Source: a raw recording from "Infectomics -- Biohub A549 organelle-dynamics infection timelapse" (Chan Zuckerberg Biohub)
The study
Live A549 human lung adenocarcinoma cells are filmed on Mantis, a combined label-free and light-sheet fluorescence microscope, in three conditions: uninfected (nothing added), dengue virus and Zika virus, both at MOI 5. Each condition has 81 fields from one well.

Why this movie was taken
It is one of many fields in an organelle-dynamics infection collection, not chosen for what it shows; this well received dengue virus. Left: fluorescence, green CAAX-mScarlet (plasma membrane), magenta H2B-IFP (nucleus). Right: label-free phase of the same field, one plane. No channel reports which cells are infected. There are 11 frames, 120 min apart, from 5 to 25 h after infection (taking the archive's 'hours post perturbation' as the first frame); 0.260 µm per pixel. Fluorescence is a projection that may not span the cells' whole depth, reduced in size, with gamma 0.7 and fixed contrast; the brightest parts can saturate. Bleaching, drift and focus are uncorrected. Fields of one well can overlap, so they are not independent replicates. Other listed movies show more dengue fields, uninfected controls (B2) and Zika (B4).

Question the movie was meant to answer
How do the shape, membrane, nuclei and number of cells in a dengue-exposed well behave over this period, and does anything differ from uninfected cells?

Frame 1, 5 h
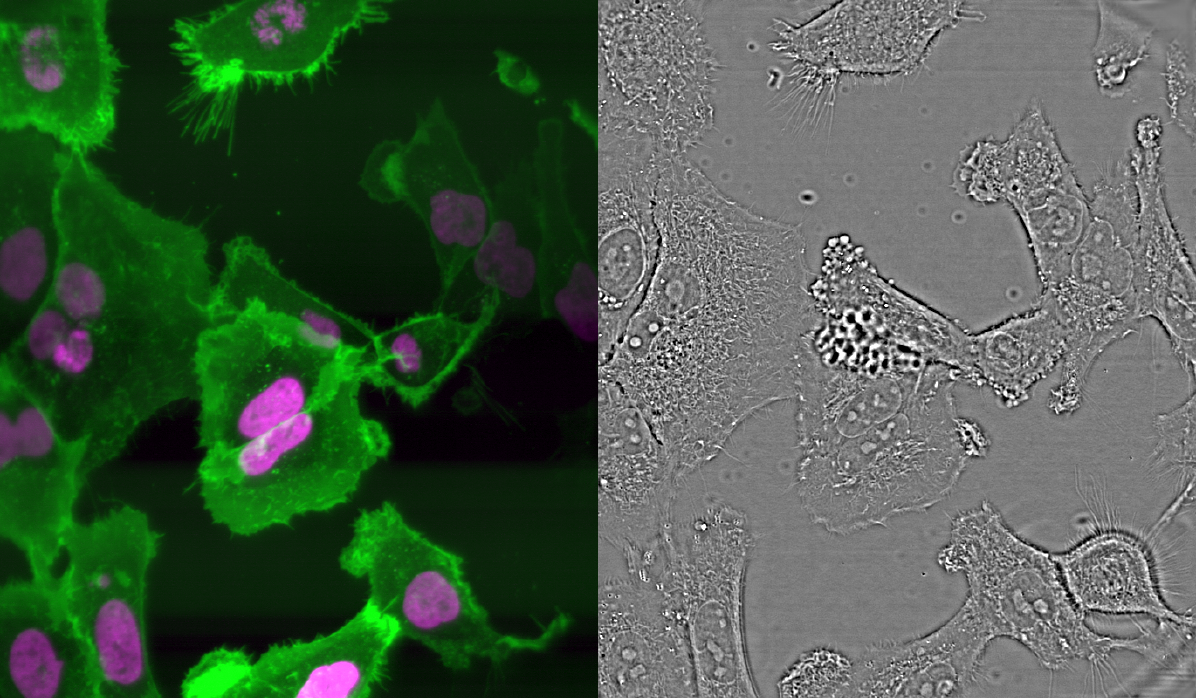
These are A549 lung epithelial cancer cells, sparse enough to spread and crawl separately while still touching some neighbours. CAAX-mScarlet, tethered by a lipid to the inner face of the plasma membrane, reports edges, protrusions and some internal vesicles; H2B-IFP reports chromatin. Phase adds nucleoli, granules and vacuoles, and also shows cells that carry little or no label. In other work, dengue enters by endocytosis, fuses in acidic endosomes and copies its RNA on remodelled ER, with new virions typically appearing from about half a day onward. The film therefore asks whether shape, adhesion, division or survival changes as that cycle would proceed.

At 5 h the population is mostly attached and well spread, with ruffled edges, spiky filopodia or retraction fibres, and mostly interphase nuclei with clear nucleoli. The top cell is probably entering mitosis: its H2B-IFP is gathered into coarse strands around a hollow, and phase shows no nucleoli there, though a shallow slice through a thick cell could look similar. An unlabelled cell at lower right is rounded and held by retraction fibres, which also suits mitosis or poor spreading. Two bright nuclei lie side by side with a membrane line running across one, so they probably belong to apposed or overlapping cells, perhaps recent sisters. Just above them lies a cluster of large, high-contrast vacuoles or droplets. The left cell holds three separate nuclear bodies, one brighter and mottled, which could reflect an earlier faulty division. Label brightness differs between cells, probably through reporter expression. None of this identifies infection: so early, it could equally be baseline A549 behaviour.

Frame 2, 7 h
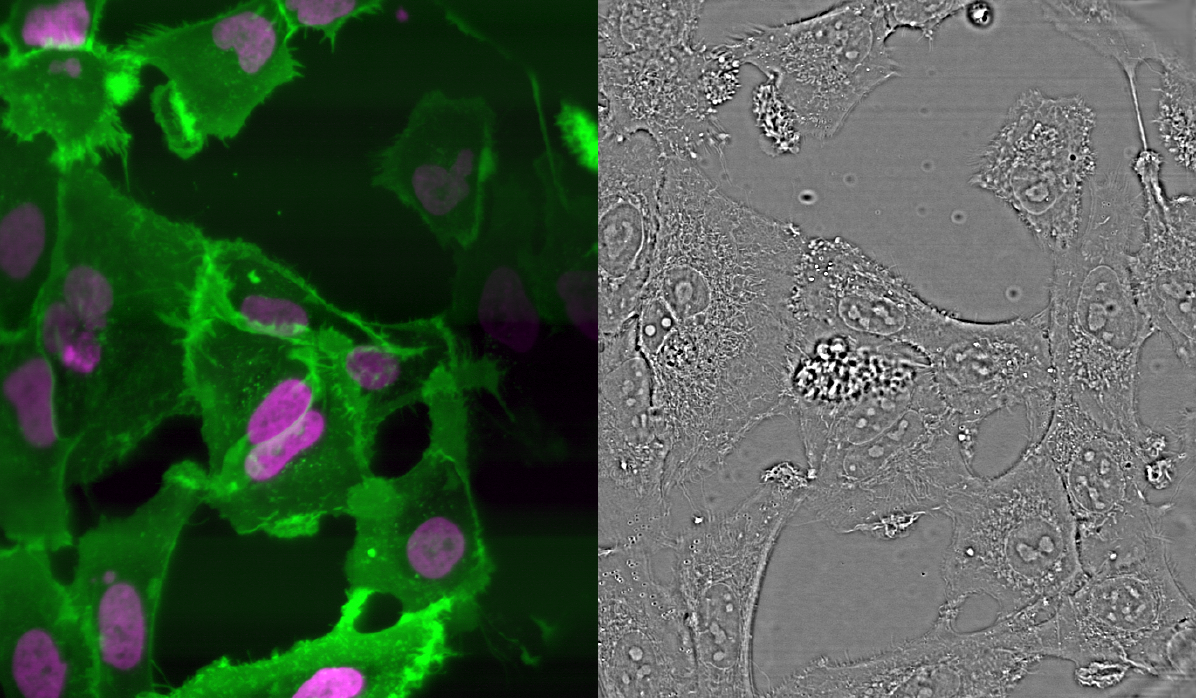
Cells are spreading and joining into a loose network, the opposite of early loss of adhesion, and two of them have probably just divided. At the top, where one cell held condensed chromatin at 5 h, two adjoining cells now share a border, with interphase H2B-IFP in both. At lower right, two flat unlabelled cells with clear nucleoli occupy the place of the rounded unlabelled one. Neither cleavage was caught between frames, so arrival of a neighbour remains possible in each case.

The bright-labelled central pair now meets the cell below and to its right, which has pushed a broad protrusion toward it, leaving enclosed gaps between neighbours. The small cell just right of the pair has flattened, and its nucleus looks rounder. This is probably ordinary actin-driven lamellipodial advance followed by stabilised contact. Contacts are also remade: the faint upper-right cell has drawn its body up and released the small cell, although phase shows its tail still against a fainter neighbour.

The bright paired nuclei remain interphase, with a CAAX-mScarlet line still running along and over them, which favours two overlapping cells. More CAAX puncta appear near these nuclei, perhaps endosomal or recycling membrane, though focus could contribute. The refractile cluster beside them persists without strong CAAX labelling, so lipid droplets or internal vacuoles are both possible. No clear death is visible, and nothing here separates dengue exposure from normal A549 behaviour.

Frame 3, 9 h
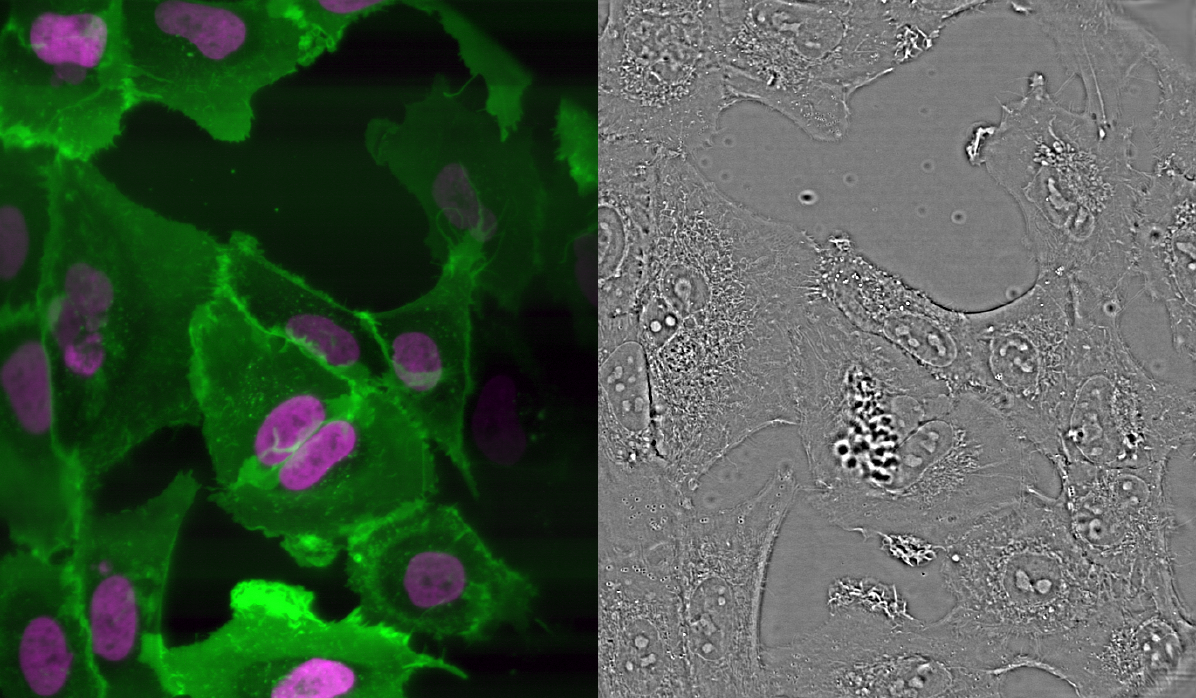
The cells keep flattening and trading contacts. The central cell body has pushed a broad lamella to the right, closing the gap it had shared with its neighbours, and smoother CAAX-mScarlet-lined borders replace several spiky edges. The brightly labelled cell at the bottom has withdrawn the arms it held against the cell above and now raises a dense ruffle, which probably marks actin-driven edge turnover. The faint upper-right cell has spread back over the small cell it had released, so that separation was temporary.

The paired nuclei have separated slightly. A CAAX band still runs from the upper junction, between the nuclei, to the lower-left edge, and phase shows a dark boundary between them, so two adjoining cells remain the likelier reading; a binucleate cell with folded membrane is less so. A branch of the band crosses the upper nucleus, probably a membrane fold or overlapping edge. The refractile cluster has shifted over that same nucleus and blurs its phase outline, so it may lie above the cell or move with its interior.

The left cell keeps its three nuclear bodies. Nuclei remain interphase and no death is evident. Nothing yet points to a dengue-specific effect.

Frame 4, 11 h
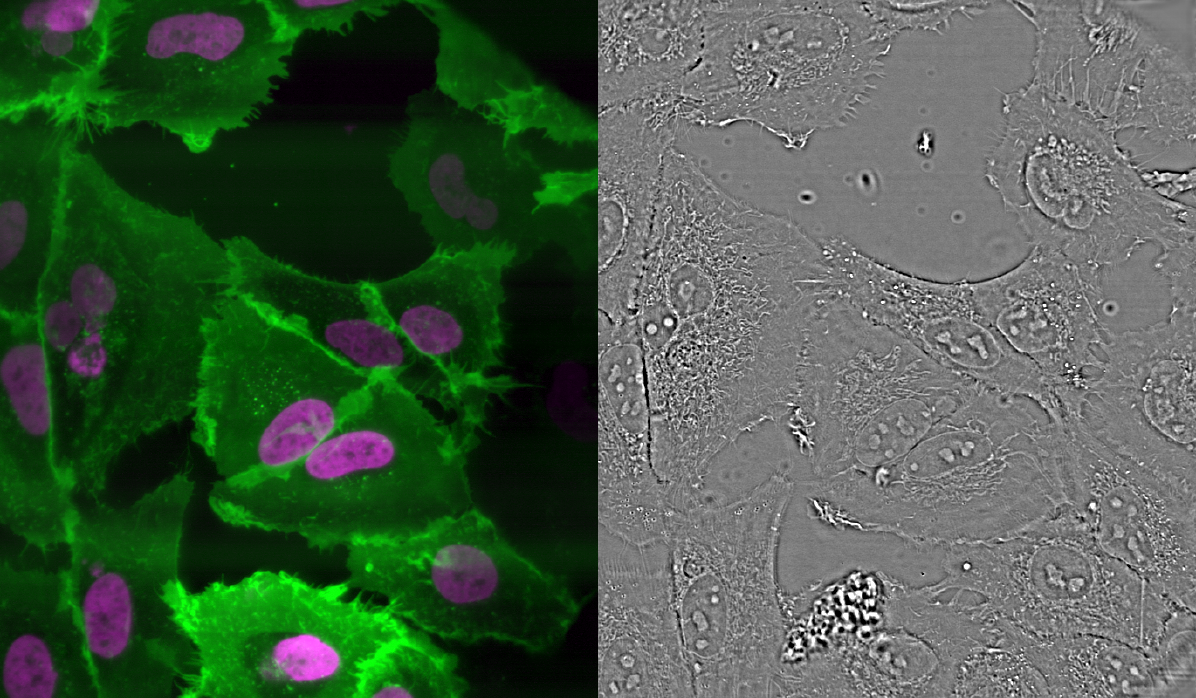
The central pair now reads clearly as two adjoining cells, probably sisters. A CAAX-mScarlet band runs between their nuclei from the upper junction to a notch in the lower-left edge, and each side has its own perinuclear puncta. The nuclei have swung to a wider angle as both cells spread. The bright lower cell has flattened its dense ruffle into a broad, spiky lamella, probably by renewed actin-driven advance.

The refractile cluster has left the central pair, and a similar one lies over the lower cell, some tens of micrometres away. That weakens a reading of it as part of one cell's interior: loose surface material is possible, though vacuole clearance and a separate new cluster are not excluded.

The left cell's three nuclear bodies are now plainly apart, as they were at 5 h, in a still-spread cell, unlike typical apoptosis. Two have smooth H2B-IFP and nucleoli; the third stays brighter and mottled over a granular zone. The faint upper-right cell's nucleus curves around a granular zone. In other work, flavivirus replication compartments gather beside the nucleus, but crowded organelles or pre-existing nuclear irregularity could do this too.

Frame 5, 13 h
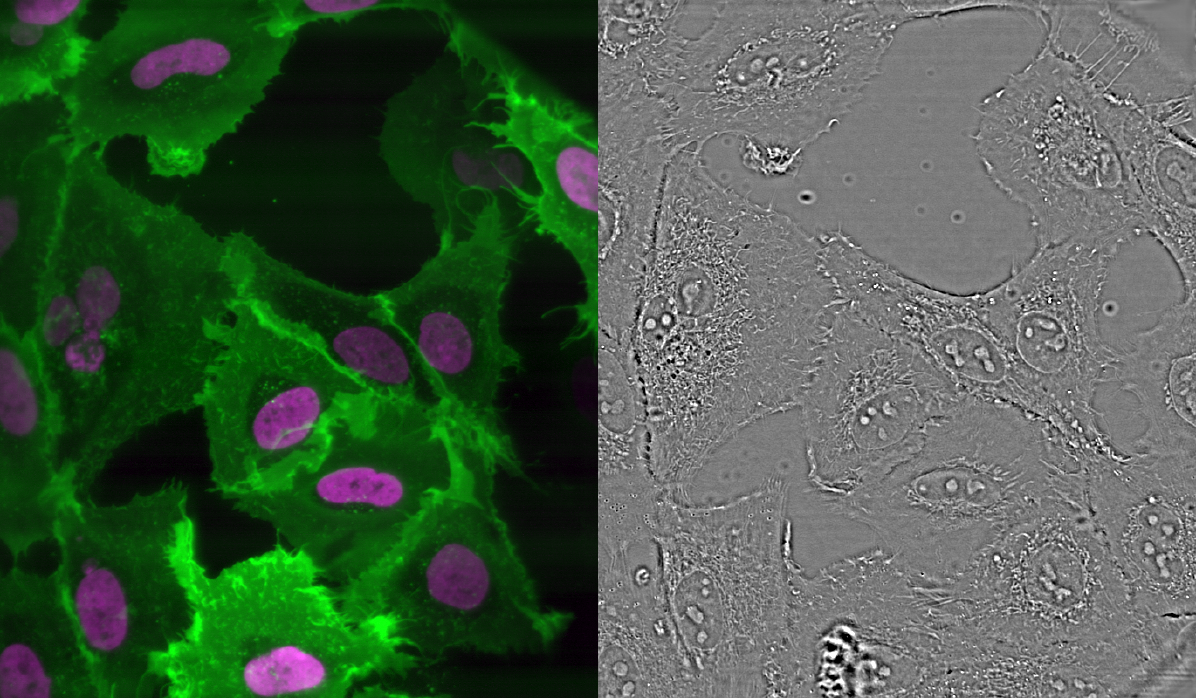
The central pair behaves as two separate motile cells, which supports the 11 h reading. Their nuclei have moved apart, and the narrow CAAX-mScarlet band between them has opened into broad, folded sheets, probably lamellae ruffling over one another as the cells shear past. The lower partner has also closed most of its gap with the larger cell below and to its right, where a denser membrane border suggests overlap. In each of the pair, CAAX puncta now sit close against the nucleus, consistent with endosomal or recycling membrane gathering there, and short surface streaks are probably microvilli or small folds.

Elsewhere, the top cell's small edge tip has become a dense ruffle, and a brightly labelled cell has moved in beside the faint upper-right cell, whose nucleus has shifted toward it.

The cell with several nuclear bodies stays spread, with coarse granules around them. The bright round spots in phase lie inside its lower-left body and are probably nucleoli. No mitosis or death is visible. Although new virions would be plausible by now, this remains compatible with ordinary A549 crawling and contact remodelling.

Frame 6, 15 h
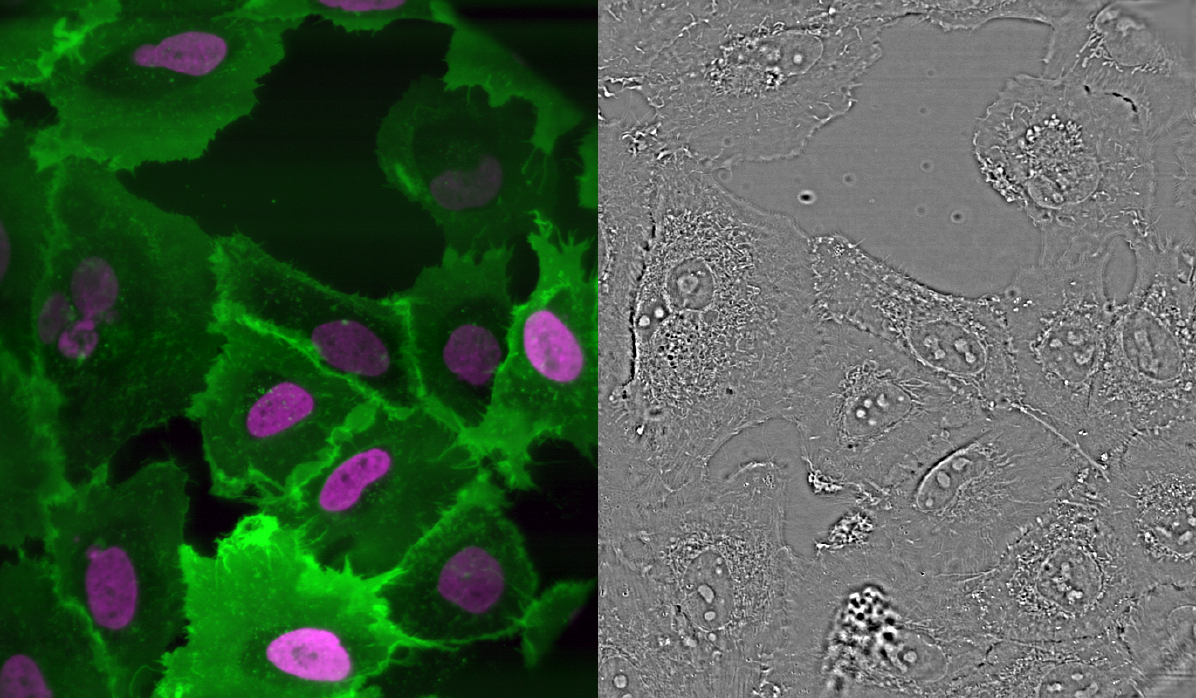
Cells are still crawling and packing together. A cell with strong H2B-IFP and CAAX-mScarlet now fills the gap to the right of the small round-nucleus cell, the neighbour of the cell above the central pair. It is probably the bright cell that stood by the faint upper-right cell at 13 h, which would mean travel of about 45 µm, though two hours between frames leaves its identity uncertain. Between the central pair, the folded sheets have drawn back into a narrow border with a few bulges, so the overlap was temporary. The lower partner's nucleus has turned and become kidney-shaped, with CAAX puncta near its concave side, perhaps where recycling membranes gather around the centrosome.

The top cell has replaced its small ruffle with a broad lamella. The refractile cluster has shifted with the bright bottom cell, so it is probably attached to or inside that cell.

The faint upper-right cell looks rounder, and its nucleus still curves around a granular zone. That could be viral membrane remodelling or crowded organelles. No mitosis, death or general loss of adhesion is visible.

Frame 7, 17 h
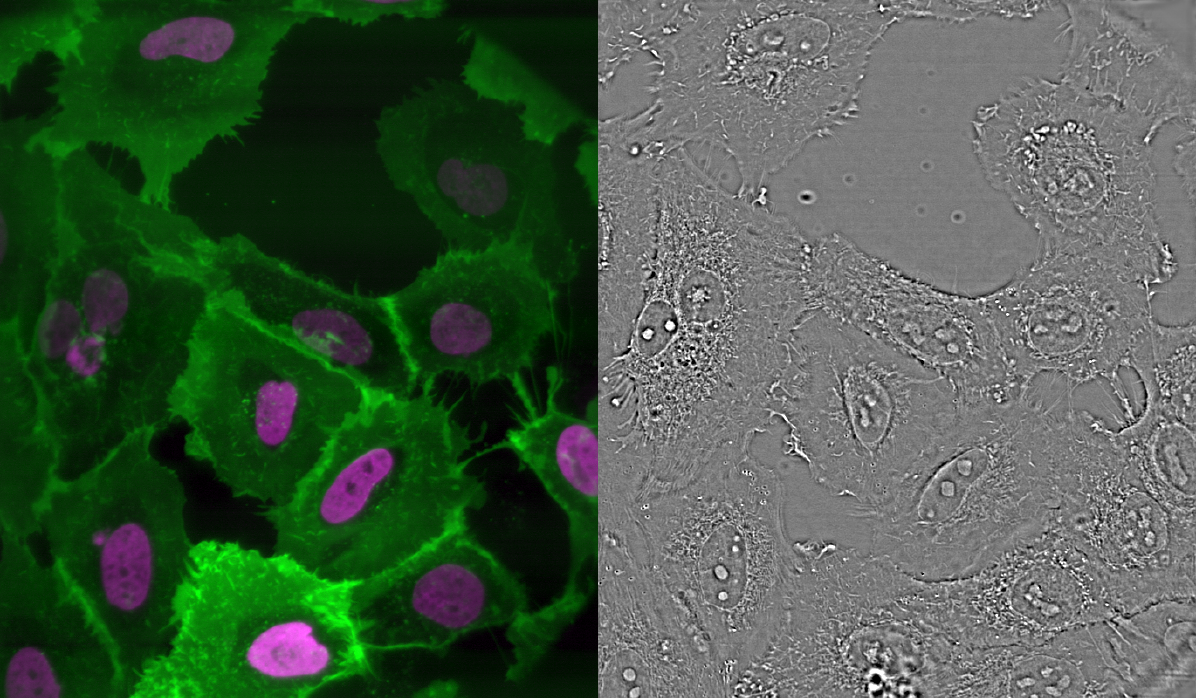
The bright cell that had wedged in beside the round-nucleus cell is probably pulling away: a similar cell now lies further down at the right edge, still tethered to the round-nucleus cell and the lower central partner by thin CAAX-mScarlet strands. These are likely retraction fibres, left where adhesions outlast the withdrawing cell body. The round-nucleus cell stays well spread and keeps its border with the cell above the central pair, so this is local contact turnover rather than general detachment.

The faint upper-right cell's nucleus has relaxed from a crescent to an oval beside the granular zone. Its indentation was therefore reversible, which weakens a lasting viral compartment as the explanation and favours shifting organelles or nuclear rotation.

CAAX-labelled streaks now cross the nucleus of the cell above the pair, probably membrane folds above or below it, though nuclear-envelope infoldings are possible. The bright bottom cell's nucleus has acquired a notch near the refractile cluster, perhaps from local pressure. No mitosis or death is visible.

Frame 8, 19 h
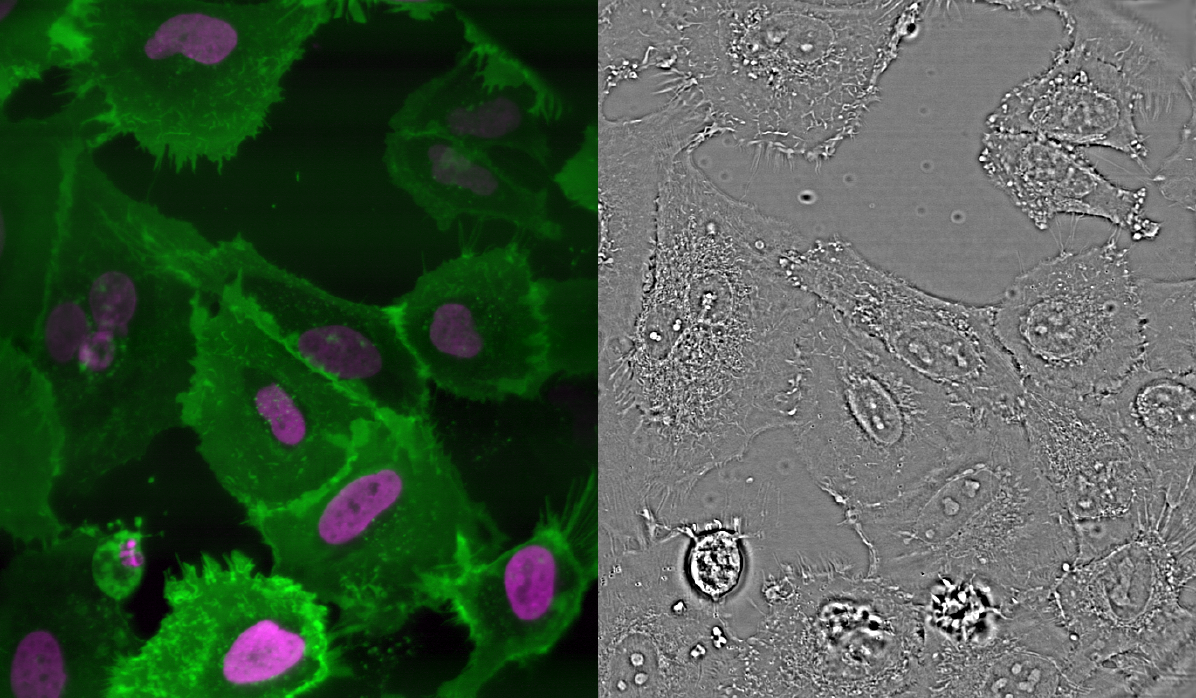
The population now shows its first probable death. The spread cell at lower left has been replaced by a small, refractile rounded body with membrane projections, surrounding fragments, and H2B-IFP collapsed into compact clumps. This favours apoptosis over mitotic rounding. A small separate chromatin body had sat beside its nucleus since 5 h, probably a micronucleus and so perhaps earlier chromosome damage. Dengue can kill cells, but one death cannot establish infection as the cause.

At upper right, two similarly dim cells share a border where one stood, so it probably divided and its daughters respread between frames. Their nuclei measure about 150 µm² each against 205 µm² for the single nucleus at 17 h, and each carries less total H2B-IFP than it did, as daughters should. Arrival of a neighbour is less likely. If so, its earlier rounder shape may have preceded mitosis.

The withdrawing bright cell has probably moved down along its leading arm; its strong H2B-IFP sets it apart from the dimmer labelled cell that lay between it and the bright bottom cell, which is missing by migration, detachment or death. A second refractile cluster and scattered CAAX puncta now lie near that spot, which makes cell debris more plausible. The central pair stays spread and joined, so adhesion is not failing generally.

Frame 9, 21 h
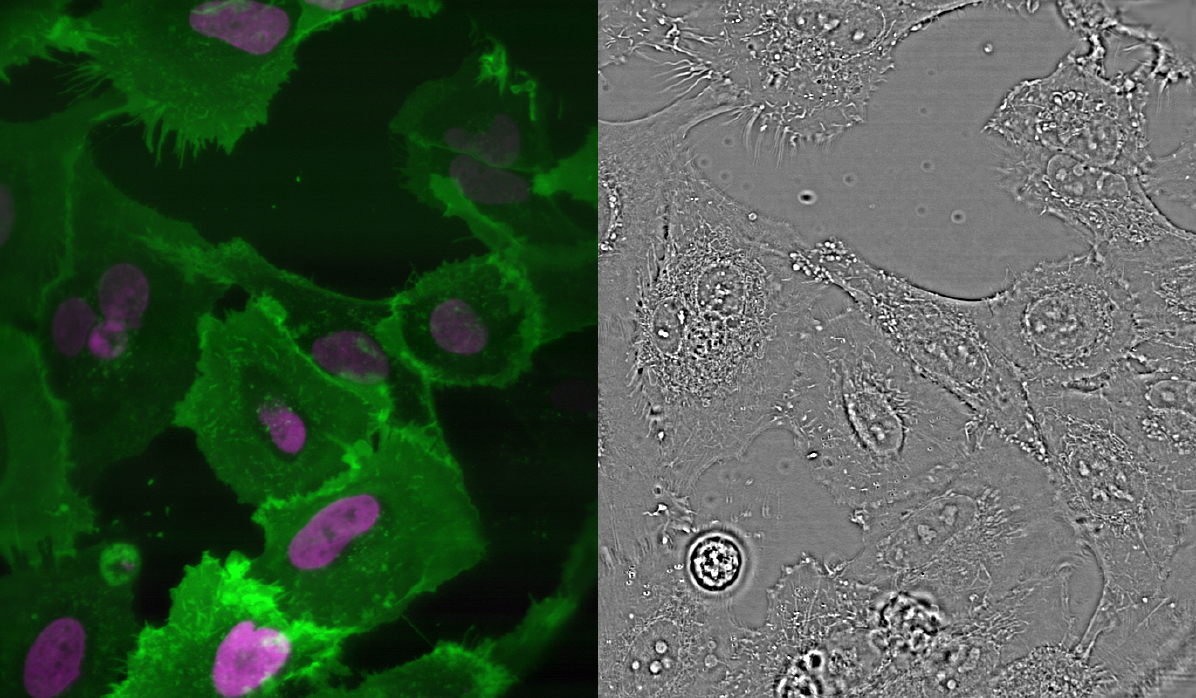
The dying cell at lower left has moved into a later stage. Its membrane projections and surrounding fragments have largely gone, leaving a smooth, refractile sphere. CAAX-mScarlet still fills a disc about 11 µm across, but H2B-IFP is reduced to one small, faint clump, a small fraction of the 19 h signal. That fits late apoptosis or secondary necrosis and argues further against mitotic rounding. The neighbours have not followed it.

The strongly labelled lower-right cell's nucleus is no longer in view, so it has probably crawled out, though detachment is possible. The lower central partner now ends there in a smooth, broad lamella, with a fine strand that may be a retraction fibre. The bright bottom cell raises dense ruffles, and both refractile clusters have shifted the same way, one now lying over its edge, as if carried on the cells.

In the upper central partner, H2B-IFP fades over one end of the nucleus, among CAAX puncta, yet phase still shows a whole oval. Its total H2B-IFP has fallen to about a third since 13 h while the lower partner's stayed level, so bleaching is not the reason; narrowing and tilt out of the imaged depth are likelier than chromatin loss. The upper-right pair remains interphase, compatible with daughters. None of this is dengue-specific.

